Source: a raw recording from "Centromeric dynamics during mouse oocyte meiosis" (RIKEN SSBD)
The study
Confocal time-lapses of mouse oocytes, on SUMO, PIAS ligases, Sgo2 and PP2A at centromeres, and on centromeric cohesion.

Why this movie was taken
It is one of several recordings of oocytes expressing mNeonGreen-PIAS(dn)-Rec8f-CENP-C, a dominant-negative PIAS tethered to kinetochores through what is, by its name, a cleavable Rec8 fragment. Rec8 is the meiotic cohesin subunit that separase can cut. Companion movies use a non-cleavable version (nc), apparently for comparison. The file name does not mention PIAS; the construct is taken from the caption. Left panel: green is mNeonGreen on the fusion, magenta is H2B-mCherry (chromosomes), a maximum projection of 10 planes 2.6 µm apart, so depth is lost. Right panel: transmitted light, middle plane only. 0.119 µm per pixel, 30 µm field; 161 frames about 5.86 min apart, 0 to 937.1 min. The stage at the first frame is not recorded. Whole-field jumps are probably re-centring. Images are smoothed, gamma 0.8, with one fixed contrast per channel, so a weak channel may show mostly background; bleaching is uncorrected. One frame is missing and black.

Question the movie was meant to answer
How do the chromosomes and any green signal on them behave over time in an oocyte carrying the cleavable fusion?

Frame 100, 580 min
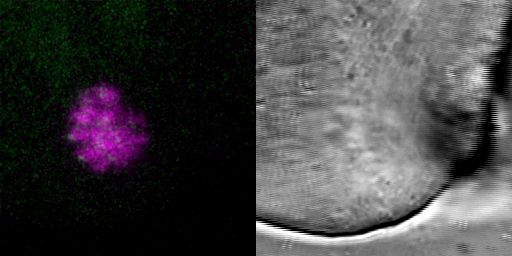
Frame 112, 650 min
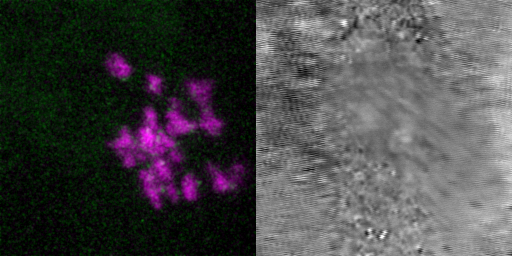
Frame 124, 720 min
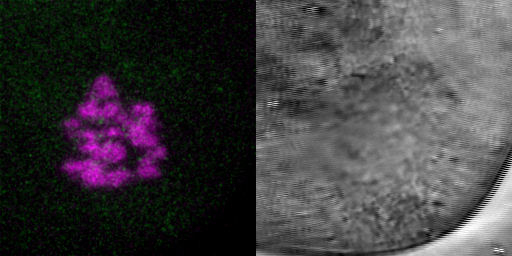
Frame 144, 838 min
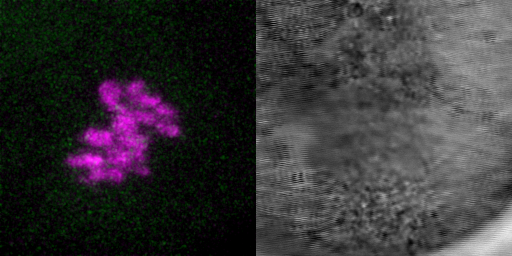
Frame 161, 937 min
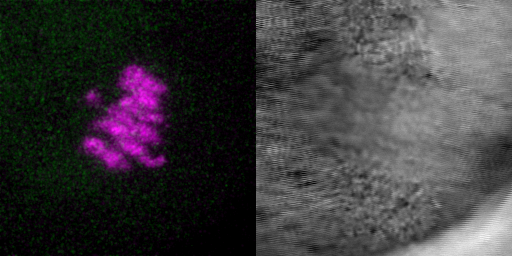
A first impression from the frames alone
Kinetochores do not reload the fusion in meiosis II although a diffuse mNeonGreen signal remains in the cytoplasm. Seen: at germinal vesicle breakdown the foci go from first detectable (70 min) to bright (82-88 min) within about 20 min. After anaphase I the diffuse signal is back near its plate-stage level, yet foci fade to near noise by about 700 min and do not return by 937 min. Inference: if the diffuse signal were mostly intact fusion, meiosis II kinetochores should reload it. Possible reasons are that separase also cut the soluble pool, leaving PIAS(dn)-Rec8 pieces without CENP-C; that cut CENP-C stubs still occupy the sites; that kinetochores no longer accept new CENP-C; or that the diffuse signal is largely autofluorescence. The first would mean that separase cuts Rec8 away from chromatin, which would change how the sensor is read. Non-cleavable companions keep part of their foci, but that does not separate retention from reloading.

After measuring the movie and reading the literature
Kinetochores load the fusion mainly once
In all six mouse egg movies a glowing test protein on the chromosomes' attachment sites dims during the first division, in five of them while the glow in the rest of the cell rises, so its failure to come back later does not show that it was cut throughout the cell.

The tests that would settle this are missing: FRAP of kinetochores, a blot of the tag, uninjected eggs and a green bleaching control. What follows rests on movies alone.

The observation is real in the main oocyte. Kinetochores load the fusion in one burst around nuclear envelope breakdown, peaking at frame 22. After anaphase I the foci fade to near noise by about 700-720 min and do not return, while diffuse green stays near its plate-stage level. It is not universal: L43 does the same, but the third cleavable movie, L23, keeps foci (36.7 late, predicted noise 21.2), so 2 of 3 fade.

The first reader argued that, if the diffuse signal were intact fusion, meiosis II kinetochores should reload. The movies weaken that step. In 6 of 6, foci already dim in meiosis I, before anaphase, and green summed over chromatin falls by 59-86%. In 5 of 6 diffuse green rises meanwhile; in L23 it does not. The three non-cleavable movies behave alike, so cleavage is not needed to explain failure to gain. One of the reader's own options, that kinetochores stop accepting new fusion, fits best, at about 50%.

Some measurements go against it. Split windows show small meiosis II gains in L23, L1 and L6, 3 of 4 scorable companions, and summed chromatin green rises in L23 (60 to 71). These gains are a few units against over 100 at first loading, and chromosomes compact at that stage, but slow uptake remains possible. The MI fall may be partly bleaching; steady mCherry cannot exclude that. Free exchange with a growing intact pool should have offset it, which is inference. In L46 the diffuse level was 9.0 before any foci formed, so it may be mostly baseline there.

Maximum projection hides depth and stacks foci in compact telophase chromatin, so the brief brightening near frames 104-105 is not read as reloading. Early clipping at 255 only understates the MI fall.

The nearest paper opened, PMC8942963, reports CENP-C mobile in interphase and far less so in mitosis in chicken cells, though with partial recovery within minutes. What is left as new is only the time course in mouse oocytes. The source paper could not be opened. Soluble cleavage and blocking stubs are neither shown nor excluded. The mechanism is untested.

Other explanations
1) Diffuse green is largely autofluorescence or non-binding product: about 25%. For: L46 diffuse is 9.0 before loading. Against: it doubles in MI in L43 and L17 with little red change; later rises are confounded by the spindle moving to the cortex.
2) Separase cut the soluble pool: about 7% as the main reason; not needed, but not tested.
3) Cut CENP-C stubs hold the sites: about 5%; cannot explain MI or nc behaviour.
4) Endogenous CENP-C or saturation fills the sites: about 8%; no test here.
5) Slow uptake continues but bleaching or dispersal outweighs it: about 5%; the small meiosis II gains favour it.
Part of the dimming at anaphase is not cleavage: nc L1 falls from about 76 to 48.

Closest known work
Nearest, opened: PMC8942963 (passages), FRAP in chicken DT40 cells: CENP-C is highly mobile in interphase and much less so in mitosis (about 30% recovery in 300 s; fitted maximum 0.62), with similar human data cited. Same: M-phase retention of CENP-C. Differs: endogenous full-length protein, other cells, minutes; its partial recovery does not predict zero uptake over hours. Left as new: only the time course of this CENP-C fusion through both mouse oocyte divisions.
PMC12436617 (passages opened): mouse oocyte separase sensor localised to chromosomes with an Scc1 site; no reloading question in what was read. PMC8629431 (passages opened): CENP-C fragment fused to TEV protease in mouse oocytes; no reloading test in what was read. PMC10721191 (abstract only): CENP-C dynamics in Drosophila oocyte prophase.

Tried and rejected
My first draft said no meiosis II gain in 4 of 4 movies; splitting the windows showed small gains in 3, so that claim is withdrawn. It also gave 2- to 3-fold diffuse rises; within MI only L43 and L17 reach about twofold. Projection: maximum projection raises noise peaks and hides depth, and compact telophase clumps pile foci up (frames 104-105; nc too). It cannot easily produce the MI fall, which is also in the summed green. Clipping at 255 early (46-114 pixels per frame) understates the MI fall; clipping at 0 makes low diffuse levels inexact. Gamma was undone and frame 101 (black) skipped. The main claim uses whole windows, not chosen frames. Raw top-20 overstates late foci, so a noise model was used. L17 nc rejected for meiosis II because the egg set leaves the field.

